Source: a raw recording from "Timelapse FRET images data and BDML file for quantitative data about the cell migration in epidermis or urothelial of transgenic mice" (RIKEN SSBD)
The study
Intravital two-photon imaging compares cell movement in ear epidermis and bladder urothelium of anaesthetised adult mice expressing the ERK FRET sensor EKAREV. Tissue is unwounded, needle-wounded (skin) or laser-ablated (bladder); some wounded mice received the MEK inhibitor PD0325901 intravenously during imaging.

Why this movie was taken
It is one of several recordings of unwounded ear epidermis; the file name indicates it was used to track nuclear displacement. No wound or drug is recorded. Grey is the CFP channel alone (840 nm excitation), not a ratio, so brightness does not report ERK activity. The label looks cytoplasmic with dark nuclei (EKAREV-NES, inferred), although the archive lists the nuclear form. Single panel, 512 x 512 pixels, 0.517 µm/pixel (about 265 µm across); 82 frames, 10 min apart, 0 to 811 min (13.5 h). Each frame is one optical plane, apparently chosen from a z-stack; focus varies, so the layer in view and the brightness can change for optical reasons. Frames are not aligned: whole-field jumps can be animal or stage motion. Smoothed lightly; fixed contrast, gamma 0.7. The bright structures are not identified in the record.

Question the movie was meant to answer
How much, if at all, do cells in unwounded ear epidermis change position relative to their neighbours over many hours?

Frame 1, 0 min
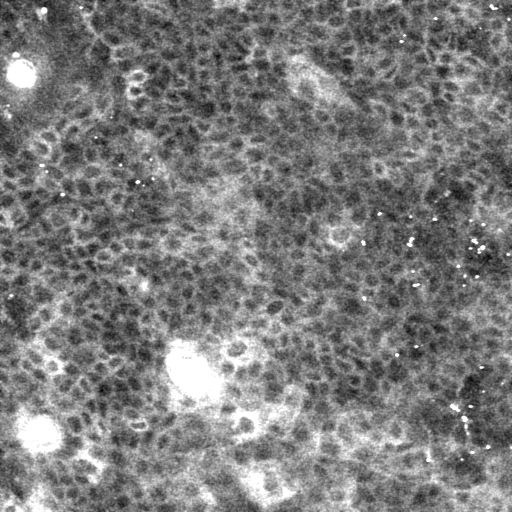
The unwounded ear epidermis is a thin, stratified sheet of keratinocytes held together by desmosomes and adherens junctions. In mouse skin generally, basal cells anchored to the basement membrane divide, and some daughters detach, rise, flatten and are eventually shed, so the barrier renews without opening. Neighbours can therefore be exchanged slowly, by division and departure, without any cell crawling. After wounding, by contrast, ERK activation is known to accompany directed migration of the sheet. This recording asks how much movement exists without that stimulus. The sensor serves here only as a cell marker: it fills the cytoplasm and leaves nuclei dark, giving each cell a trackable centre.

At the start the sheet is continuous, with no gap and no front of cells aligned in one direction. Over much of the field, nuclei sit only about 7–10 µm apart, the packing expected of basal or low suprabasal cells. Toward the lower edge, broader cells with wider cytoplasm are probably more differentiated, since the optical plane likely cuts several layers. A few keratinocytes have brighter rims, probably from more sensor, and are useful landmarks. The large saturated bodies, roughly 15–30 µm wide, are probably hair shafts or follicles, which would interrupt the sheet as fixed anchors. Motion cannot be judged yet.

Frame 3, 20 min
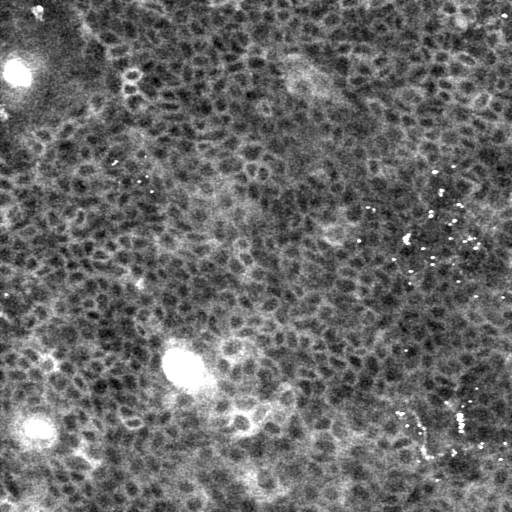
The keratinocytes hold their places: over 20 min no cell visibly exchanges neighbours, as expected where desmosomes and adherens junctions tie the sheet together and no wound has given it a direction to move. The two bright-rimmed cells stacked side by side near the upper follicle remain in contact, and the bright cells beside the large central follicle keep their spacing. Cells and hair structures move together by about 2–3 µm, so this is motion of the ear or stage and not migration.

The broad, bright cells fade, including the one ringing a large nucleus right of centre and those near the lower edge, while small, closely packed nuclei sharpen over much of the field. Keratinocytes could not differentiate or be replaced across so wide an area this quickly; the optical plane has probably dropped slightly toward the basal layer. This supports reading the broad cells as suprabasal, lying over a dense proliferative layer. I see no clear division or departure.

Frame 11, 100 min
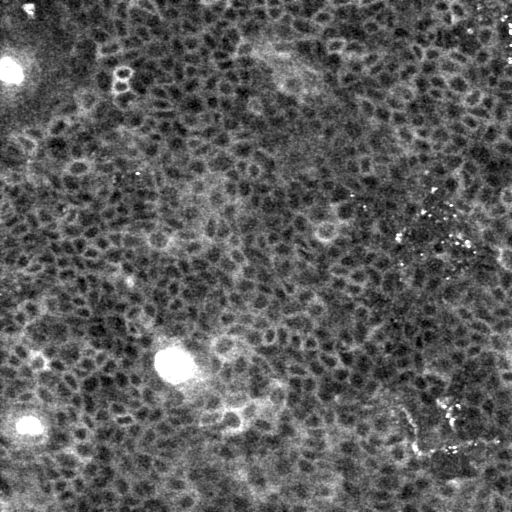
The keratinocytes keep their neighbours for another 80 min, so the unwounded sheet still behaves as a fixed mosaic. The stacked bright pair near the upper follicle stays joined. The narrow, bright-rimmed cell below the central follicle keeps its distance from that pair and from the broad bright cell to its right to within about 1 µm, even though these landmarks lie about 175 and 56 µm apart. Cells and hair structures together shift about 5 µm, which is tissue or stage motion. Adhesion probably holds the cells in place, with no wound to trigger directed migration; any rearrangement here is below what I can resolve.

The broad suprabasal cells beside the central follicle and near the lower edge brighten by 30–60 min, then fade again by 70–100 min, while small, crowded nuclei sharpen. This reversal fits the plane rising and falling between layers, and not cells differentiating or leaving. I see no convincing division or loss, which is unsurprising if turnover takes days.

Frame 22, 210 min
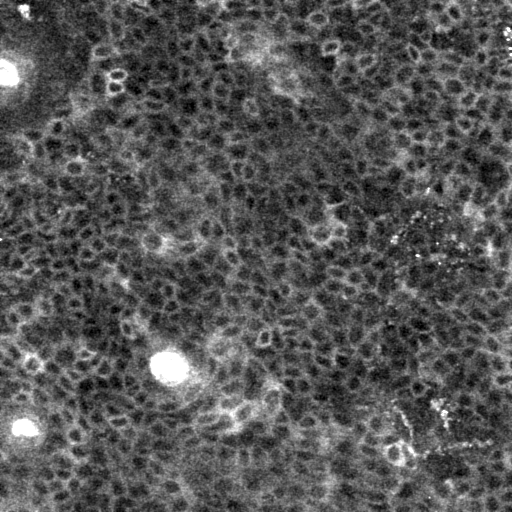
The unwounded keratinocytes still keep their places, now for 3.5 h. The stacked bright pair near the upper follicle remains joined and keeps its roughly 150 µm spacing, to within about 1 µm, from another narrow bright-rimmed cell, one lying beside the central follicle and not the one below it. These cells and the follicles all shift about 2–3 µm together, so the ear or stage moved, with no directed migration through the sheet.

A bright-rimmed cell and a smaller one adjoining it in the lower right, beside the granular line, become distinct by about 160–170 min, blur briefly near 180 min and are clear again to 210 min. They could be daughters of one division or cells with more sensor entering the plane; I saw no parent dividing, and a dim ringed cell already lay there at 100 min, so refocusing is the safer reading. The broad cell beside the central follicle peaks near 120 min, then blurs as the narrow cell next to it sharpens, which again fits a plane moving between suprabasal and deeper layers. No loss is convincing.

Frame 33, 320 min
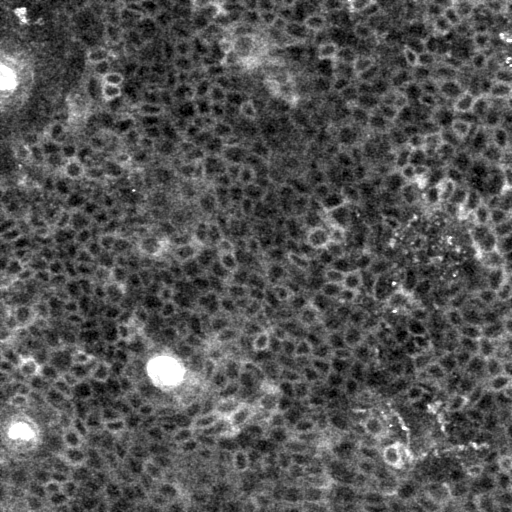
The unwounded sheet is still a fixed mosaic after more than 5 h. The stacked pair near the upper follicle and the narrow bright-rimmed cell, about 150 µm apart, keep their spacing to within about 1 µm. The follicles and most landmark cells share a 2–3 µm shift, so the tissue or stage moved. The adjoining bright cells in the lower right stay in contact, though one has dimmed; nothing shows they were born together.

The clearest change borders the granular patch on the right. From about 260 min, keratinocytes along its upper and outer edges sharpen from blurred brightness into broad, rimmed cells with dark nuclei, but they do not advance into the patch. They are probably suprabasal cells entering focus as the plane or tissue tilts; a real rise in sensor level is less likely. The granules vary from frame to frame while the patch stays put, so they show no directed transport, and their identity remains uncertain. I see no convincing division or loss.

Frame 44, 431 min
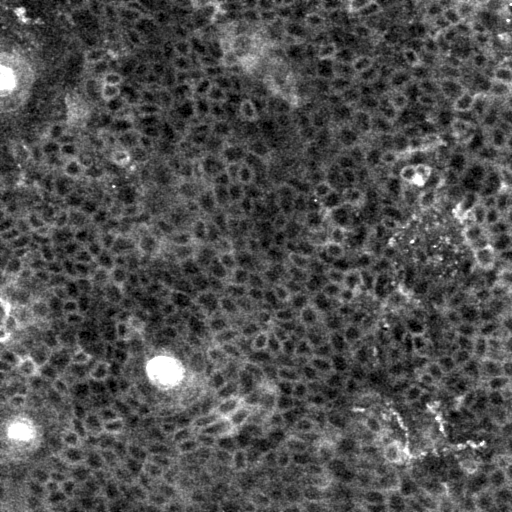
The unwounded sheet keeps its neighbours past 7 h, but it is not perfectly rigid. The stacked pair by the upper follicle stays joined and keeps its roughly 150 µm distance from the narrow bright-rimmed cell to within about 1 µm, while the follicles barely shift. Around the granular patch, however, many cells within about 55 µm have edged toward it together, by about 1.6 µm (median) since 100 min. They move with their neighbours, so this is slow deformation of the sheet, or an optical plane following tilted cell columns, more than crawling.

Above the patch, two adjoining nuclei stand out over a bright wedge of cytoplasm. The wedge brightens to a plateau by about 340 min, and the rims around the nuclei sharpen from about 370 min. Nuclei and wedge were already there at 320 min, so the pair is not the product of a division in this interval. The broader cells between this pair and the patch's outer edge blur by 431 min, while a round-nucleated cell on that edge sharpens from about 380 min. Such mixed changes suggest that local tilt or a small depth change is sampling different layers; altered sensor level is possible. The lower-right bright pair also fades in place, so I cannot call it cell loss.

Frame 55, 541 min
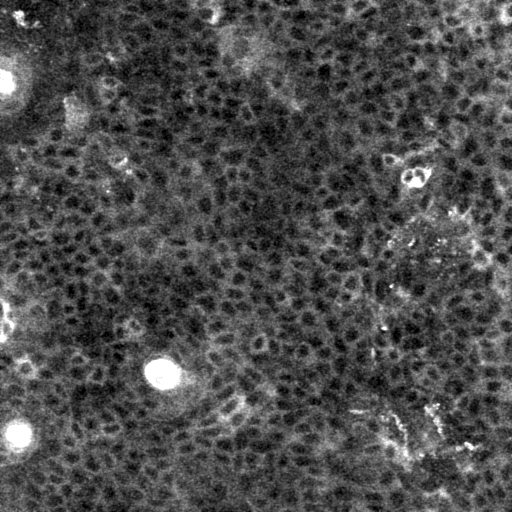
The unwounded keratinocytes still hold their neighbours after 9 h. The stacked pair by the upper follicle has faded but stays joined, about 150 µm from the narrow bright-rimmed cell to within about 1 µm. These cells and the central follicle share a shift of only 1–2 µm. The cells around the granular patch continue their slow joint shift toward it, now about 2 µm since 100 min, while tracked granules stay put to within about 0.5 µm. Cells and granules therefore probably lie in different layers, with the granules nearer the acellular surface.

Above the patch, the adjoining pair with the bright wedge sharpens, while the rimmed cells on the patch's outer edge stay bright to about 480 min, then dim. Opposite changes so close together fit a local change in the depth being sampled. Beside the pair, a small cell body at the end of a narrow bright strand gains a clear rim from about 480 min. Both were already present, so it neither arrived nor grew a process. The strand could be its extension, perhaps that of a dendritic immune cell, or just overlapping keratinocyte borders. I see no convincing division or loss.

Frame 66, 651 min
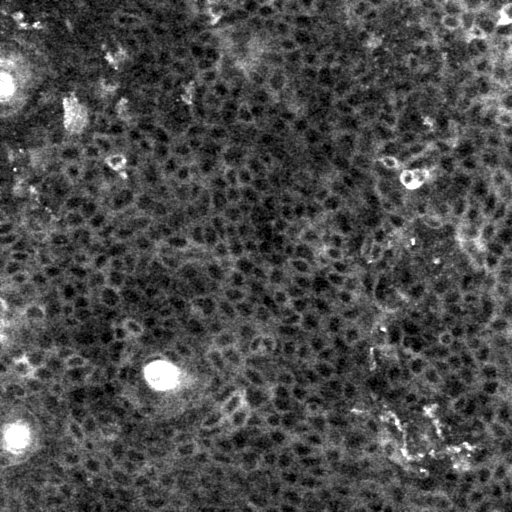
The unwounded keratinocytes still hold their neighbours after almost 11 h. The stacked pair by the upper follicle is now too faint to measure, but the adjoining pair above the granular patch keeps its roughly 165 µm spacing from the central follicle to within about 1 µm, as the follicles drift about 1 µm. Cells around the patch go on closing in slowly and together, by about 0.5 µm in this interval. The narrow bright-rimmed cell fades in place. A second nucleus emerges close beside it at about 600 min, between it and a neighbour already there at 541 min. The first nucleus keeps its shape and tilt throughout, with no rounding, so the newcomer more likely entered from another depth than by division.

Above the patch, one cell of the adjoining pair dims after 611 min while its partner stays bright. The small neighbouring cell sharpens as its strand fades, which probably puts body and strand at different depths; retraction is not shown. Many granules in the patch's upper part disappear while separate keratinocytes sharpen on its inner margin. The granules probably occupy a different depth from these cells, although they could be changing too. No loss is convincing.

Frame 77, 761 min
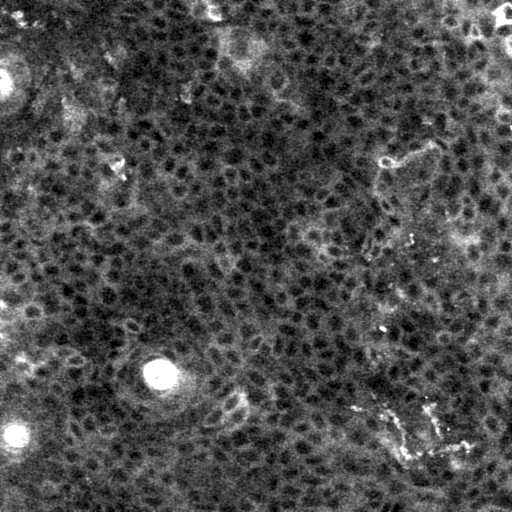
The unwounded keratinocytes keep their neighbours past 12.5 h. The small rimmed cell above the granular patch stays about 160 µm from the central follicle and about 116 µm from the narrow bright-rimmed cell, each to within about 1 µm. Cells around the patch still edge toward it together, by about 1 µm since 651 min.

The adjoining pair above the patch fades from about 690 min, its bright cytoplasm spreading into a dim, pale territory about 30 µm across by about 750 min; the strand runs along its upper edge. The territory is probably one flattened, differentiated keratinocyte. No gap opens, so the plane may have moved locally outward. Departure, death or terminal differentiation of the pair remains possible, because neighbours are slowly closing in, although I see no nuclear fragmentation.

Between the upper and central follicles, a bright rounded cell beside a compact bright body brightens further as its nucleus narrows to a slit. It could be condensing, or leaving the plane.

The strand had not retracted: it returns by about 720 min and joins the small body, which could be a cell with a process squeezed along the border, or a bright keratinocyte edge. A broad cell near the top also gains a clearer nucleus while bodies beside the upper follicle fade, supporting a wider change in depth.

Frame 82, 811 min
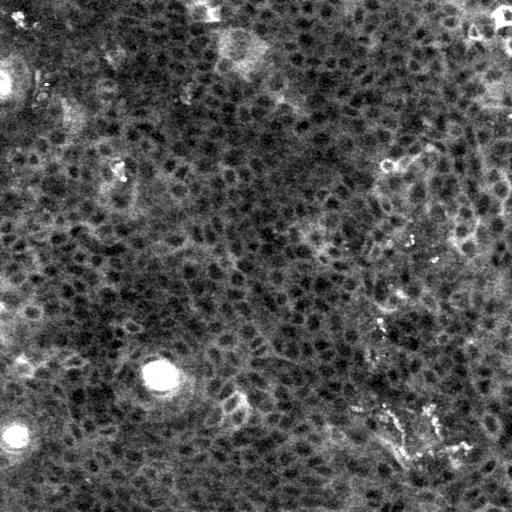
The unwounded sheet ends the 13.5 h with neighbours still together but locally deformed. The small rimmed cell above the granular patch still lies about 160 µm from the central follicle, to within about 1 µm, as both shift by 1–2 µm or less. Cells within about 55 µm of the patch have by now moved toward it by about 4 µm (median) since 100 min, with neighbours moving alike. This is no crawling front; it is either deformation of the living sheet or a plane following tilted cell columns.

The pale territory beneath the strand gives way from about 781 min to several dark nuclei with rims, and brightness farther along resolves into rimmed cells by 791–811 min. Crowded keratinocytes have probably come back into focus beneath a flattened one. The pair's bright cytoplasm does not return with them, so whether the pair was lost or lies at another depth stays open. At the same moment, about 781 min, the slit-like nucleus of the rounded cell between the follicles disappears, leaving a compact bright body. Such a coincidence points first to a shift of plane. The strand broadens and encloses darker spaces, which slightly favours keratinocyte borders over a single dendritic process.

I see no convincing division, and two possible losses. Changing focus leaves slow vertical turnover untested, so the neighbour stability shown is lateral.

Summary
The unwounded epidermis maintains its barrier as a continuous, layered keratinocyte sheet, with cells probably held by desmosomes and adherens junctions. In mouse skin generally, basal division and upward departure renew it. Over 13.5 h, tracked cells kept their neighbours while tissue and follicles drifted together by roughly 13 µm, about half of it in the first 100 min.

The stacked pair near the upper follicle stayed joined and about 150 µm from a narrow bright-rimmed cell beside the central follicle until 541 min, after which the pair became too faint to measure. The sheet was not rigid, however. From 100 to 811 min, cells within about 55 µm of the granular patch shifted toward it together, by about 4 µm (median). A smaller shift, about 2.4 µm, converged near a rounded bright cell between the upper and central follicles. No gap opened, and tracked granules stayed put.

Broad, probably suprabasal cells and crowded small nuclei alternated in view, notably around the central follicle (0–120 min) and above the patch (690–811 min). About 12% fewer nuclei were resolved by the end, so the plane probably crossed layers. I saw no convincing division, and two possible cell losses remain unresolved.

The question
Partly answered. The keratinocytes I could follow showed no detectable neighbour exchange and no migrating front. Around the central follicle, landmark spacings held to about 1–2 µm over the whole recording: the stacked pair (0–541 min) and an angular bright cell about 71 µm from the central follicle are the best evidence. Beside the granular patch, cells moved a few micrometres relative to the rest of the sheet, but with their neighbours. This could be slow tissue deformation, closure over departing cells, or a plane sliding along tilted cell columns; one plane cannot separate these. A second recording of unwounded ear epidermis also shows local convergence, near a granule-bearing site beside a follicle.

Focus changes interrupt many tracks, so rare exchanges and vertical movement could be missed. Without a wounded comparison, this movie cannot show that absence of a wound causes the stability.

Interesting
1. Between the upper and central follicles, a round, rimmed cell with a dark nucleus (431 min) brightens, its nucleus narrows, and from about 781 min only a compact bright body remains; neighbours shift slightly toward it. Above the patch, two nuclei in bright cytoplasm fade into a pale territory (690–750 min) and the bright cytoplasm does not return. Either could be dying or differentiating, or simply leaving focus. In a human skin model, granular cells complete the shape changes of cornification within hours, and nuclear DNA begins to leak minutes after flattening (PMC7099034). Confidence in loss is low. Full z-stacks with a caspase or membrane-integrity reporter would test this.

2. The angular cell near the central follicle and the small cell with a strand kept their neighbours for hours. They could be resident Langerhans cells or dendritic epidermal T cells, whose bodies stay in the basal layers while their long projections are anchored toward the surface (PMC6023976), but keratinocytes with more sensor are at least as likely. Confidence is low; Langerin or γδ T-cell reporters would decide.

3. The granular line in the lower right keeps an angular outline, with sides about 25–40 µm long, from 100 to 811 min, and granules near the patch stay fixed while living cells shift beside them. They could mark corneocyte borders or surface debris. Confidence is high for persistence, low for identity. Spectral z-stacks in sensor-negative mice would test autofluorescence and depth; gentle tape-stripping would test surface origin.

